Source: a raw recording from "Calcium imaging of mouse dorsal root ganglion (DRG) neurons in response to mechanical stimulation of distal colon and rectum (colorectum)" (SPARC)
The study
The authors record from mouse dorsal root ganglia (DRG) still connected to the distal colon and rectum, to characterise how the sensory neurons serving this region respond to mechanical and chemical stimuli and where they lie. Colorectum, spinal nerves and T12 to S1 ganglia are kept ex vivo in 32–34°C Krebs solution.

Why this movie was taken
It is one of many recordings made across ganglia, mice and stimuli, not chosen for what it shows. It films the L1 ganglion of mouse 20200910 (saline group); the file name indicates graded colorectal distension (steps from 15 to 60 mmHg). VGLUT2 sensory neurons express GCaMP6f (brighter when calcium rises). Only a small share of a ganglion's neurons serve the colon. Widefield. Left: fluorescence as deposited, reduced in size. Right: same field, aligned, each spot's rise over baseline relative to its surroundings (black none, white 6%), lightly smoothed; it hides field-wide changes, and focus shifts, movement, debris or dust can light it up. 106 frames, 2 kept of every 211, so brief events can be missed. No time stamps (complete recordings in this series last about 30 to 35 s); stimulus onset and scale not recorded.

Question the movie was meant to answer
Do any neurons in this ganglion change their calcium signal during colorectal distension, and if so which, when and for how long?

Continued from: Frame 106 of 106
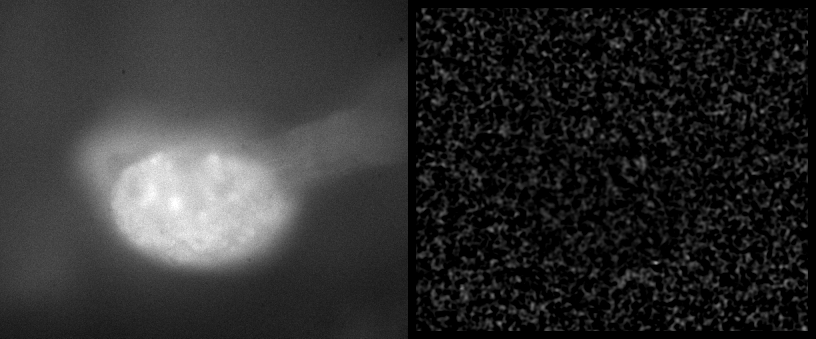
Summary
Colonic sensory neurons in the L1 ganglion should fire when stretch opens mechanically gated channels in their endings in the gut wall or mesentery. Spikes reaching the soma admit calcium, and GCaMP6f brightens. Times below assume a 30–35 s recording.

The ganglion was pulled aside four times, at about 2–5.5 s, 7–11.5 s, 13–17 s and 19–23 s (frames 7–18, 24–37, 43–56 and 61–75). Each shift started and ended abruptly, lasted about four seconds and was larger than the last, from about an eighth to a third of a soma diameter. This pattern probably reports the four distension steps. Bright cells and dust changed with position, but only two somata stood out. One upper-middle soma rose alone by 1 to 2 per cent as the second displacement began and decayed before it ended, probably after a short train of spikes. A different soma, about two soma diameters away across a bright cell, rose by roughly 1 to 1.5 per cent from the last release and stayed up to the end (frames 75–106). It could be weak firing or a slow optical change.

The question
Partly. One neuron in the upper middle of the ganglion probably changed its calcium signal, from frame 24, strongest at frames 27–28 and largely gone by frame 30, about two seconds in all. Its onset within a frame of the second displacement links it tentatively to distension, but it did not respond to the first, third or fourth, and chance coincidence is possible. A second, separate neuron in frames 75–106 is doubtful. No visible cell fired throughout any displacement or followed all four. There is no pressure record, but the displacements give a probable timetable: another recording of the same ganglion shows four on nearly the same frames. Deep, weak or very brief responses, and any change shared by the whole ganglion, could have been missed.

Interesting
1. One soma probably fired at the start of the second pull and fell silent while the pull continued. A rapidly adapting splanchnic afferent could do this; mesenteric afferents, found only in the splanchnic pathway, often adapt rapidly to distension (PMC6288476). Failure at the larger pulls argues against a neuron that codes pressure, unless it had become unresponsive. I am moderately sure it fired, and unsure why. Repeated distensions with synchronised pressure, steps in random order, no-stimulus controls and retrograde labelling from the colon would test this.

2. A second soma brightened after the largest pull ended and stayed bright for about nine seconds, although the ganglion was back in a position where this cell had been dimmer. The same place also brightened late, more weakly, in the other recording, so it may be a reproducible feature, either after-activity or something optical about that spot. My confidence is low. A calcium-insensitive reference fluorophore would separate calcium from optics, and blocking spikes with lidocaine would test for firing.

3. The ganglion moved in four graded, timed steps. Published work with this type of preparation used four 5 s distension steps from 15 to 60 mmHg (PMC6513768), so gut inflation pulling through the nerves is the likely cause. Such traction might itself excite axons, so a response locked to it need not start in the gut wall. Tugging the nerve without distension, and distending with the nerve slack or anchored, would test this.

